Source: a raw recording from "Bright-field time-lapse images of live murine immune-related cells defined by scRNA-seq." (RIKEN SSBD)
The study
The depositors filmed single live mouse cells without labels, then isolated each with an automated cell picker and profiled it by single-cell RNA sequencing, which gave its type. One set covers three cell lines (T cell, leukemia, hematopoietic progenitor), apparently imaged as a mixture (inferred from the file name); another covers primary blood CD4+ T, CD8+ T and B cells.

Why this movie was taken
It is one of many recordings in a collection pairing label-free images with sequencing-defined cell types; it was not chosen for a particular event. This cell was typed as T cell line. Greyscale bright field, one focal plane, Nikon Ti2-E, 20x objective; brightness is optical contrast and depends on focus, not a reporter. 30 frames, 1 min apart, 0 to 29 min. The field is a 32 x 32 µm crop, enlarged 4x to 0.08 µm per pixel, so fine detail is interpolated; contrast is fixed and no frames were dropped or averaged. The crop appears re-centred on the cell (inferred), so travel cannot be read. No treatment is recorded; medium, temperature and substrate are unknown.

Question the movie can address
Do the cell's outline, size and internal bright-field texture change over 29 min, and if so how and when?

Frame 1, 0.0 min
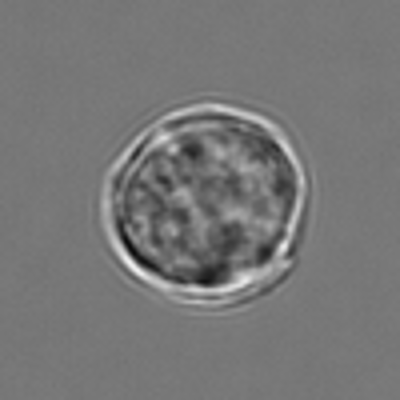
This is a single cultured mouse T-lineage cell, intact and rounded: a nearly circular body about 16 µm across with a continuous edge. That is roughly twice the diameter of a resting blood T cell and fits a proliferating line, whose cells carry more cytoplasm and a larger nucleus as they grow toward division.

In such cells a thin actin cortex, pulled taut by myosin and tied to the plasma membrane, sets the outline. Where the cortex weakens, pressure pushes out blebs; where actin polymerises, the membrane spreads into ruffles or a leading edge. Inside, the nucleus normally fills most of the volume, with mitochondria and vesicles packed around it.

Here the rim is not uniform. A second contour runs just inside the edge along the upper left, and a thin fold or lip projects at the lower right, probably a small ruffle, a shallow bleb or a membrane flap at another height. The interior is mottled, with refractile grains and darker patches, but no nuclear envelope, nucleolus or condensed chromosomes can be identified with confidence in one focal plane.

With no treatment recorded, the movie tests how far cortex and contents reorganise spontaneously over 29 minutes. One frame cannot tell whether the cell is at rest, motile, cycling or stressed.

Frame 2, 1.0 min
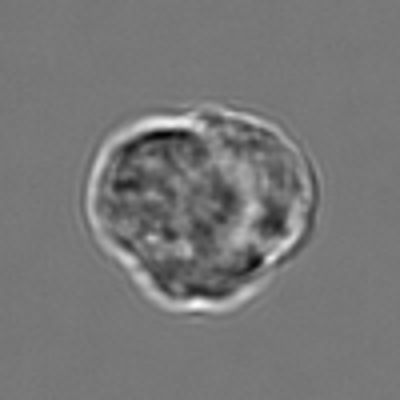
The cell is actively reshaping its cortex. Within one minute the near-circle has become a lobed body about 18 µm wide and still about 16 µm tall, with broad bulges on the left, right and bottom, a notch at the top and shallow indentations along both lower flanks.

Probably myosin tension is uneven around the actin cortex. Tauter stretches pinch in while pressure pushes cytoplasm out where the cortex is weaker. The bulges contain mottled material rather than looking clear, so they suggest deformation of the whole body more than fresh, organelle-free blebs. The wider profile need not mean a larger volume, since the cell could have flattened or rolled.

The lip at the lower right is no longer distinct, and the double contour at the upper left has become a single rim. Individual grains cannot be matched between the frames, so the contents have either been stirred or turned through the focal plane. A paler band now sets off the right lobe, but whether it borders the nucleus is unclear.

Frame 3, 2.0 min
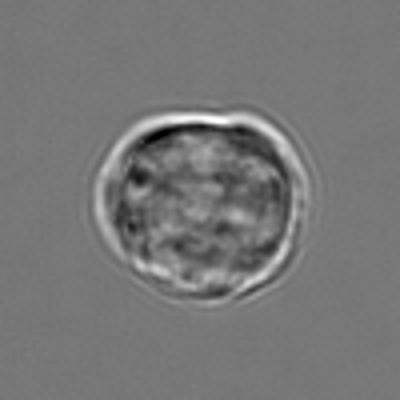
The cell has pulled most of its lobes back in and is nearly round again, so the deformation at 1 min was a passing fluctuation of the cortex. The body is now about 17 µm wide and 15 to 16 µm tall. The lower-left indentation has filled out and the broad bottom bulge has flattened, leaving only a shallow dip along the top. Probably actomyosin tension has evened out around the cortex. In other cells, membrane bulges commonly retract within a minute or two as actin and myosin rebuild beneath them. A lobed cell rolling to present a rounder profile would look similar.

Along the bottom and lower right, a thin crescent now lies outside a bright inner contour. It may be a shallow bleb or thin membrane skirt, or the body's edge at another height.

The pale band that set off the right lobe has gone and the mottling is rearranged throughout. That makes it a poor candidate for a stable nuclear border, though rotation could also have hidden one.

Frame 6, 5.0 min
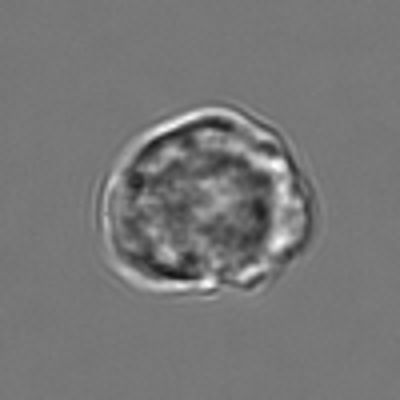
The cell keeps deforming and rounding up, so the recovery at 2 min was a brief phase and not a return to rest. By 3 min it had stretched to about 19 µm wide, with a tapered left side and an uneven right lobe. By 4 min it was nearly round again at about 16 µm, and it is now irregular once more. Actomyosin probably contracts and relaxes locally, but one-minute sampling could miss faster cycles, so no period can be assigned.

Activity now favours one side. The right and lower-right margin is scalloped, with small protrusions and a notch, while the left edge stays smooth. The right side was also uneven at 3 min, which hints at short-lived polarity, though blebs and ruffles cannot be told apart here.

A darker, rounded central region is now set off by a pale band on its right and upper sides. It could be the nucleus with displaced cytoplasm around it, but focus or folded membrane could produce the same border.

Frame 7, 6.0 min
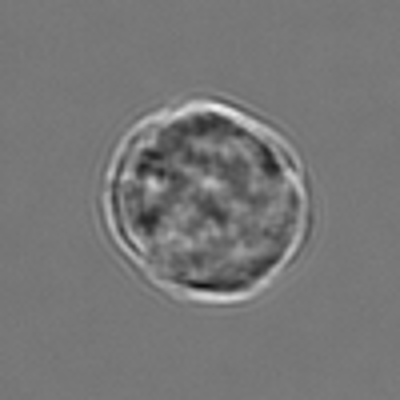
The cell has rounded up again and smoothed its ruffled side, so the polarity suggested at 5 min did not last even a minute. The scallops and notch along the right and lower-right margin are gone, and the body is now about 16 µm in both directions. Cortical tension has probably evened out there, drawing the protrusions back in.

The left margin, smooth a minute ago, now carries a thin crescent, about 1 µm deep, between an outer edge and a second inner contour. A small notch marks its upper end, and a shorter crescent lies at the upper right. These narrow, grain-poor spaces fit shallow blebs, where membrane lifts off the cortex, better than the earlier whole-body lobes did. A flattened membrane skirt, or the cell having rolled, remains possible.

The dark central region and its pale border have vanished into general mottling, which weakens their reading as the nucleus and surrounding cytoplasm.

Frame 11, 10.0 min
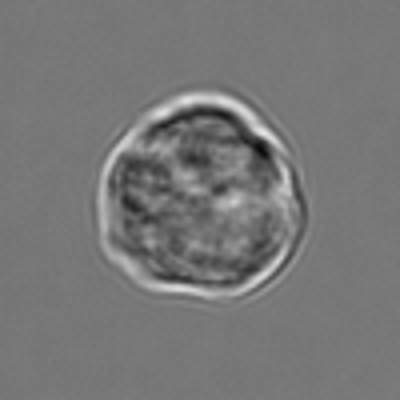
The cell keeps cycling between stretched and rounded shapes, ending nearly round at about 16 to 17 µm after two brief elongations. It bulged toward the lower left at 7 min, reaching about 18 µm wide by 15 µm tall, rounded by 8 min, bulged left again at 9 min and has now drawn that bulge in. Alternating bouts of cortical yielding and actomyosin contraction probably drive this. The swing resembles a 2 min rhythm, but sampling each minute could create that by aliasing.

Elongation has repeatedly run along the same axis, as at 1 and 3 min, and its left end tapered at 3, 7 and 9 min. That argues against free tumbling and for a preferred deformation axis, so 6 min was too early to dismiss lasting polarity. Travel remains unreadable.

The left crescent has gone, and a thin one now lies along the right margin, probably a shallow bleb or membrane skirt. Small dark grains, possibly vesicles, stood out on the left only at 9 min; no nuclear border holds steady.

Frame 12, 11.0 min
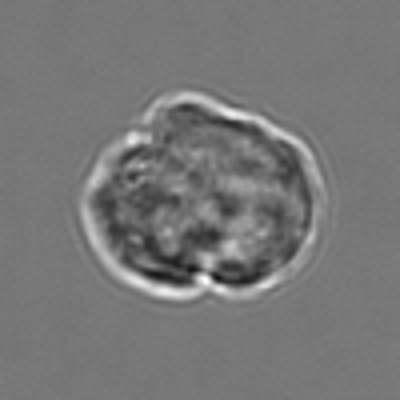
The cell has stretched again and, for the first time in these notes, its cortex is sharply pinched. It is now about 19 µm wide with its height unchanged near 16 to 17 µm, along the axis used before, which strengthens the case for a preferred deformation axis. A narrow cleft cuts into the bottom margin, and a stepped notch breaks the upper left.

Probably actomyosin has tightened locally at these two points while neighbouring cortex yielded. The bulge beside the upper notch looks smoother and poorer in grains than the rest of the cell, so it fits a bleb there better than the earlier mottled lobes did. The bottom cleft could be a local contraction, or a crease where two bulges meet.

Opposed notches might suggest a cleavage furrow, but they are offset, no separated chromosomes are visible, and earlier indentations vanished within a minute, so persistence is the test. The right-hand crescent at 10 min has gone, consistent with a transient bleb or skirt.

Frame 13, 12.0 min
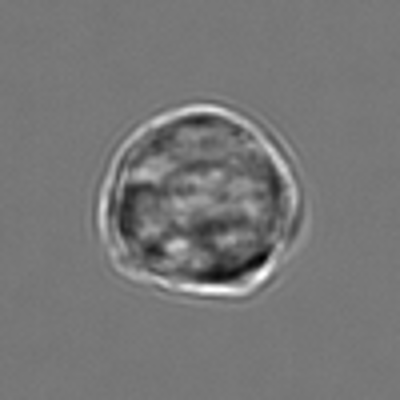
The cell has drawn itself back into a compact, nearly round body about 16 µm wide and 15 µm tall, erasing both pinches within a minute. The bottom cleft and upper-left notch have gone and the smooth bulge beside the notch has been absorbed, so the persistence test counts against a cleavage furrow. They were probably creases between bulging stretches of cortex, smoothed as actomyosin tension evened out, though the cell rolling could hide them.

The visible profile has shrunk by roughly a fifth. A volume loss that large and fast is unlikely without a known osmotic change, so the cell has more likely grown taller as it rounded.

Rounding is incomplete: the lower right keeps a blunt corner, and thin crescents lie along the left and right margins, again fitting shallow blebs or membrane skirts. Crescents also accompanied the rounded shapes at 2, 6 and 10 min, so they may be membrane left slack as the body contracts. The contents are rearranged again, with no definite nuclear border.

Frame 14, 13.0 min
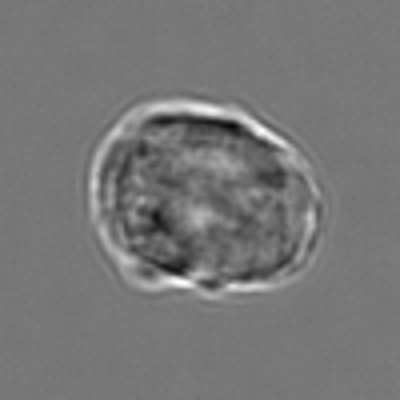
The cell has stretched again along its usual axis, to about 18 µm wide with its height still near 15 to 16 µm, but this time much of the extension comes from its margins. The grainy body inside has barely widened, at roughly 13 µm, while the thin crescents at its left and right ends have grown into grain-poor caps about 2 µm deep. Pressure has probably pushed organelle-poor cytoplasm outward at both ends, as broad shallow blebs. Thin actin-filled lamellae, or a flattened skirt seen as the cell tilts, would look similar.

Caps accompany stretching here, which weakens the 12 min idea that crescents are just membrane left slack by contraction.

The blunt lower-right corner has smoothed out, while two small bumps now project from the lower-left and bottom margins, probably little blebs or ruffles. Small dark and bright grains, perhaps vesicles, stand out on the left, as dark ones did at 9 min, but no nuclear border is clear.

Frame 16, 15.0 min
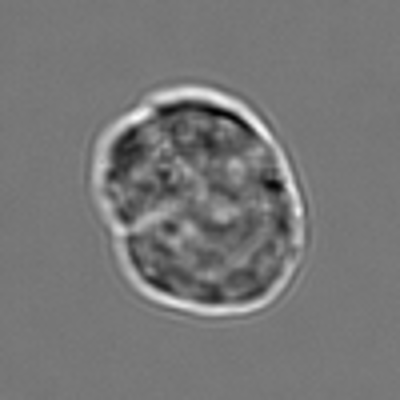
The cell has changed the direction in which it elongates. The caps and small bumps of 13 min were mostly reabsorbed as it rounded to about 17 by 16 µm at 14 min, when a thin, scalloped skirt stood out at the lower right, probably ruffling or blebbing membrane. That skirt has now been drawn in, and the cell has stretched to about 19 µm long and 16 µm across, its long axis running steeply from upper left to lower right. The stretch is as strong as that at 13 min, but turned by roughly 45°. This weakens the 10 and 11 min case for a fixed deformation axis, unless the whole cell has turned.

The cortex is also indented on the left, where a crease runs roughly 5 µm inward from the margin, with a shallower step at the upper left. The crease is probably a surface fold between two bulges, pinched by local actomyosin tension. A one-sided cleavage furrow would look similar, but nothing matches it on the opposite side and no separated chromosomes are visible.

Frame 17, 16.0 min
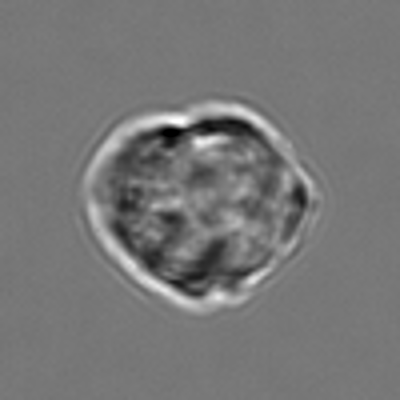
The cell has swung its long axis back to the usual direction, now about 18 to 19 µm wide and 17 µm tall, so the reorientation at 15 min was as brief as the earlier shape changes. The deep left crease has opened into a smooth margin within a minute, as expected of a surface fold and not of a cleavage furrow. The cortex instead dips at the top and bottom, probably where actomyosin tension is now locally higher. No single turn of the rounded body easily carries both the old crease and the old upper-left step to these sites, which favours active remodelling, though tumbling with deformation remains possible.

The right end has drawn out into a blunt point, set off from the grainy body by a pale inner contour, and a thinner grain-poor cap lies on the left. Caps at both ends of a stretched cell recall 13 min and fit shallow blebs or lamellae. The two dips are nearly opposite, but without visible separated chromosomes, division is unsupported.

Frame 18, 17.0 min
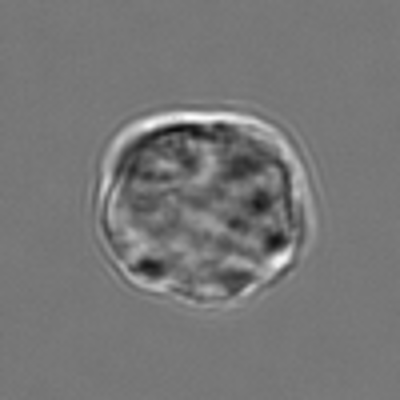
The cell has contracted into a compact, rounded body about 17 µm wide and 15 to 16 µm tall, ending the stretch along its usual axis. The opposed dips at top and bottom have both smoothed out within a minute, so they too fail the persistence test for a cleavage furrow. Probably actomyosin tension has evened out around the cortex. The visible profile is smaller both ways, which again fits a cell growing taller as it rounds better than one losing volume.

The blunt right-hand point has been drawn back, leaving a longer, shallow grain-poor crescent along that side, with a thinner one on the left. Crescents now accompany both stretched and rounded shapes, so neither slack membrane nor stretching alone explains them; shallow blebs or skirts remain likely.

Several compact dark spots about 1 to 2 µm across stand out on the right and lower left. They may be vesicles or lipid droplets moved into focus, or membrane folds; none traces a nuclear border.

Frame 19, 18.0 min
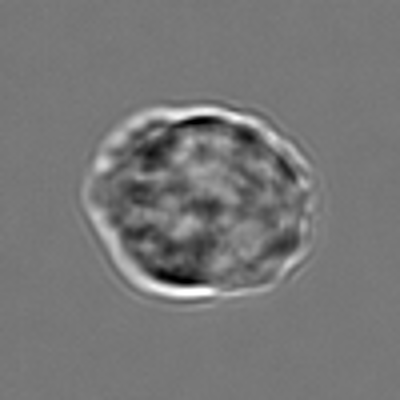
The cell has begun another modest stretch along its usual axis, to about 18 µm wide while its height stays near 15 µm. Probably the cortex has yielded at the two ends while actomyosin keeps the flanks taut. The left end has drawn out into a blunt, grain-poor taper. On the right, the long crescent of 17 min has given way to a finely scalloped margin, perhaps small blebs or ruffles breaking up a smoother skirt.

A tapered left with an uneven right also appeared at 3 min, so this asymmetry can recur. That lends some support to a preferred axis after the excursion at 15 min, though chance or rolling could produce it too.

The compact dark spots of 17 min can no longer be matched. Lipid droplets should outlast a minute, so they have either moved out of focus or were membrane folds that opened. The mottling is again rearranged, with no definite nuclear border.

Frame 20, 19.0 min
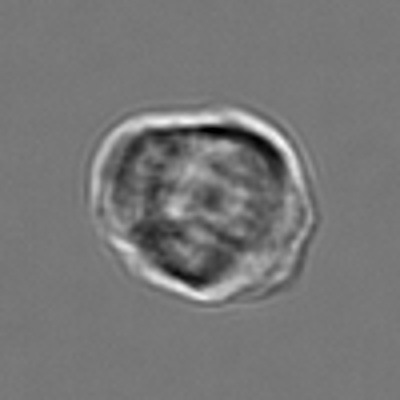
The cell is holding its stretch and becoming slightly more elongated, instead of rounding up within a minute as most earlier stretches did. It is still about 18 µm long, but has narrowed to about 15 to 16 µm across, and its long axis has begun to tilt toward the lower right. Probably actomyosin is keeping the flanks taut while the ends stay yielded, though slow rolling could give a similar change. The left taper has rounded into a blunt end with a thin crescent about 1 µm deep. A step now breaks the lower-left margin, and the grainy body narrows to a blunt point at the bottom.

On the right and lower right, the fine scallops have given way to a broader grain-poor band, about 2 to 3 µm deep, with an uneven outer edge. Probably small blebs merged or a thin lamella spread there while the organelle-rich body was drawn away from the edge; tilting of the cell could expose a similar skirt. The lower right was also skirted at 2 and 14 min, hinting at a recurrently weak or active stretch of cortex.

A dark central spot sits near one at 18 min, but one possible match cannot identify a nucleolus.

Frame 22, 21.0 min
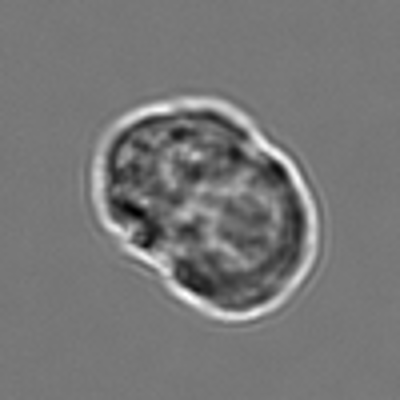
The cell has brought a slow stretch to a clear oblique elongation and formed a shallow waist. Its long axis has grown step by step, from about 17 µm at 17 min to 19 µm at 20 min and 20 µm now, without the one-minute reversals seen earlier. Over the same minutes it has swung from nearly horizontal, through about 25° at 20 min, to about 40° now, running from upper left to lower right. The middle is only about 13 µm across. The uneven lower-right skirt was still present at 20 min but is now a smooth, rounded lobe with mottled contents almost to its edge. Probably organelle-rich cytoplasm flowed into that expansion while actomyosin tightened at the flanks; turning of the whole cell could account for part of the swing.

The indentations behave differently this time. The lower-left step has stayed near the same place since 19 min, and the upper-right dip was already present at 20 min and is now clearer. Together they suggest a steadier contractile constriction than the earlier one-minute creases. A cleavage furrow is worth testing again, but no separated chromosomes are visible.

A rounded area about 6 µm across with a pale border lies in the right lobe, where texture was also smoother at 20 min. It may be part of the nucleus, though focus could produce the border.

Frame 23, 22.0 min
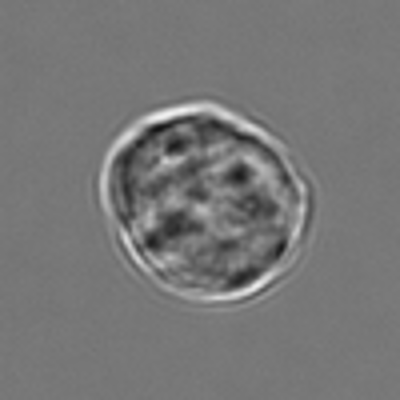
The cell has contracted out of its oblique stretch into a compact, rounded body about 17 by 16 µm, and the waist has gone. The lower-left step, which lasted from 19 to 21 min, is now a smooth curve, and the upper-right dip has opened into an almost straight flank between blunt corners at the top and right. The constriction was therefore longer-lived than the one-minute creases but still reversible, so the 21 min case for a possible furrow fails. Probably actomyosin relaxed at the waist while tension evened out around the cortex, with the straight flank still taut; the cell turning could also hide the indentations.

Shallow grain-poor crescents line the left, lower-left and right margins again, fitting small blebs or membrane skirts. The rounded, pale-bordered area of 21 min is lost among mottling and dark patches 1 to 2 µm across. It has either left the focal plane or was never a nuclear border.

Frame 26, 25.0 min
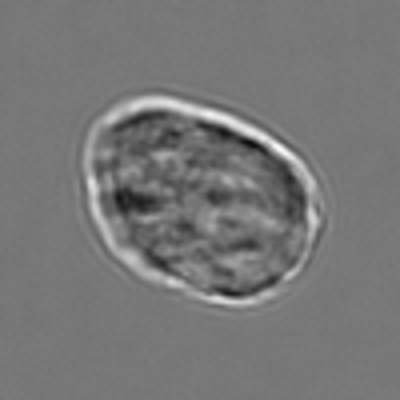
The cell has gone through another stretch, contraction and stretch, ending smooth and oblique. At 23 min it was about 19 to 20 µm wide, with a sharp cleft at the upper right and a shallower dip nearly opposite. These lie across the middle of the cell, as the waist did at 21 min, but turned with the long axis, so the same constriction may have re-formed. By 24 min the cell was compact, about 15 by 16 µm, and both pinches had gone, which again argues against a cleavage furrow. Actomyosin probably tightened locally at the waist, then around the whole cortex; a grain-poor skirt at the lower left at 24 min may be membrane left outside the contracting body.

The cell is now about 20 by 15 µm, tilted about 30° from upper left to lower right, within the range seen at 20 and 21 min, so elongation probably has a few recurring directions, though turning could contribute.

At 23 min, dark grains, perhaps vesicles, crowded the left while the right lobe was smoother, consistent with a nucleus there, as guessed at 21 min. That division is now lost in streaks lying roughly along the cell, perhaps contents drawn out by the stretch or surface folds.

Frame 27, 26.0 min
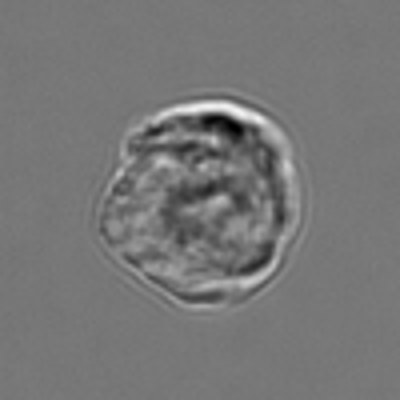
The cell has contracted along its oblique axis into a compact but angular body, about 16 µm wide and 16 to 17 µm tall. Its long axis has shortened from about 20 to 17 µm while its width stayed near 15 µm, so the visible profile has shrunk by about a sixth, much as in the contraction at 12 min. Probably cortical actomyosin shortened the long axis and the displaced cytoplasm went into height, out of the plane, since a volume loss that fast is unlikely.

The shortening was uneven. A notch now breaks the smooth upper-left end, and streaks run inward from it beneath the top margin for several micrometres, as if the surface had buckled. That favours folds over drawn-out contents for these streaks, and perhaps for some of those at 25 min, although none can be matched.

Along the bottom, a grain-poor crescent 1 to 2 µm deep has opened outside a bright inner contour, probably a shallow bleb or skirt, as in earlier contractions. A small dip marks the lower right, but it and the notch do not form a furrow. The irregular dark central patch has no clear nuclear border.

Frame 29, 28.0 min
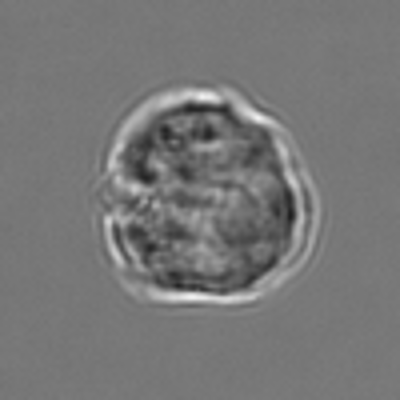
The cell has stretched and shortened once more, and its left tip has become a puckered fold. At 27 min it was about 18 by 16 µm along its usual axis, with the 26 min notch gone, a blunt point on the left and a thin, uneven skirt at the right and lower right. It is now about 17 µm both ways. A ragged break about 4 µm wide interrupts the left rim near where the point was, with fine grains and faint membrane at its mouth. Probably actomyosin pulled the tip inward and creased the surface, though rotation could also expose such a fold. No matching cleft lies opposite; the shallow dip at the upper right is offset, so division remains unsupported.

Grain-poor crescents line the right and lower left, as in earlier contractions.

Dark grains crowd the left, while an arc bounds a smoother area about 5 µm across on the right. This echoes 21 and 23 min and modestly strengthens the guess of a right-sided nucleus, but the arc was not evident a minute earlier.

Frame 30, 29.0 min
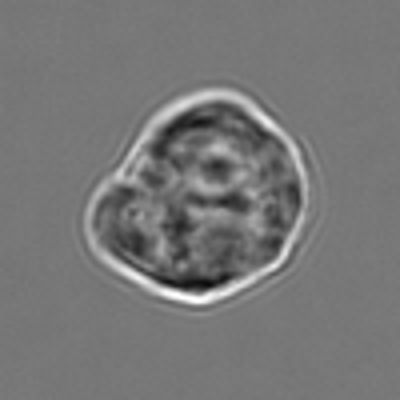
The cell has pushed its left side out again, turning the puckered fold of 28 min into a rounded lobe about 5 to 6 µm across. The lobe's mottled contents suggest that organelle-bearing cytoplasm flowed in, probably where cortex yielded. A notch on its upper side may be a remnant of the fold, still held by local actomyosin. Rotation could also present the fold this way.

The grain-poor crescents on the right and lower left have gone, and the margin is now mostly a single rim with blunt corners at the bottom and lower right, as if taut between them.

The right-hand arc has vanished, again weakening the guess of a right-sided nucleus. A dark spot about 2 µm wide inside a pale ring now sits above a dark bar about 5 µm long. A nucleolus, vesicle, chromosomes or fold could look like this in one plane.

At about 18 by 17 µm, the cell ends the movie near its starting size: 29 minutes of reversible remodelling, with no visible division or lasting polarity.

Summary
A T-line cell holds its shape through an actin cortex that myosin pulls taut against internal pressure. Where tension rises the surface pinches, and where it falls cytoplasm pushes out. This cell, probably working this way, never settled. It was nearly round at 0 min, lobed at 1, rounder at 2, then alternated between stretched and compact shapes to the end. Clear stretches reached about 18 to 20 µm (3, 9, 11, 13, 15, 20 to 21, 23 and 25 min), and compact phases measured about 15 to 17 µm (4, 6, 8, 10, 12, 14, 17, 22, 24 and 26 min). Most stretches lasted about a minute. One instead built up steadily from 17 to 21 min, lengthening from 17 to 20 µm as its axis swung oblique. Most clefts vanished within a minute. A waist was clear at 21 min, and its lower-left indentation lasted from 19 to 21 min, but both had gone by 22 min. Grain-poor crescents, probably shallow blebs or membrane skirts, came and went. At 28 min the left tip was puckered, and by 29 min it was a mottled lobe. No division was seen, and travel could not be read.

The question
Partly answered. The outline clearly changes, repeatedly and reversibly, from one minute to the next: compare the near-circle at 0 and 10 min with the dipped, pointed body at 16, the waist at 21 and the lobe at 29. Mean size shows no clear trend (about 16 µm across at 0 min, 18 by 17 µm at 29), but the fluctuations grow: the visible profile changed by about 5% per minute in the first ten minutes and 10 to 13% afterwards. Three other T-line cells filmed the same way changed by about 3% per minute. Volume cannot be measured, because rounding, flattening and tilting alter a single-plane profile. The mottling is as unlike after one minute as after twelve, and turning the images in plane does not restore the match. Another T-line cell kept a bright inclusion and a nucleus-like ring recognisable throughout, so such contents can be followed when they hold still. Stirring, rolling out of plane and focus cannot be separated here. How the changes arise is inferred.

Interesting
1. Stretched and compact shapes tend to alternate from frame to frame, more regularly than shuffled frames would, and four other cells from the set did not do this. It could be a cortical contraction cycle near 2 min; pulsed actomyosin contractions elsewhere have periods of 60 to 200 s (PMC8982894). Confidence is moderate that the alternation is real, low on its period, since faster cycles would alias. Test by filming every few seconds.

2. The cell makes furrow-like waists that reopen (16, 19 to 22, 23 to 24 min). They could be local actomyosin contractions unrelated to division. Confidence is high that the indentations were transient, moderate on the cause. Test with myosin and F-actin reporters, with and without a myosin inhibitor.

3. Most stretches share one broad direction (15 and 29 min are exceptions), and fine texture is slightly stronger on the left, clearly so at 21 and 28 min. This could reflect weak internal polarity, with nucleus and organelles on opposite sides. Confidence is moderate on the direction and low on the polarity, and the pale ring and dark bar at 29 min remain unidentified. Test with DNA, centrosome and mitochondrial labels in z-stacks.

4. Grain-poor crescents accompany both stretched and rounded shapes, so they may mix blebs, lamellae and slack membrane. Confidence is moderate that they recur, low on their identity. Test with membrane and actin labels: a new bleb should initially lack cortical actin, as in T cells with reduced Arp3 (PMC7028084), whereas a lamella should be actin-rich.

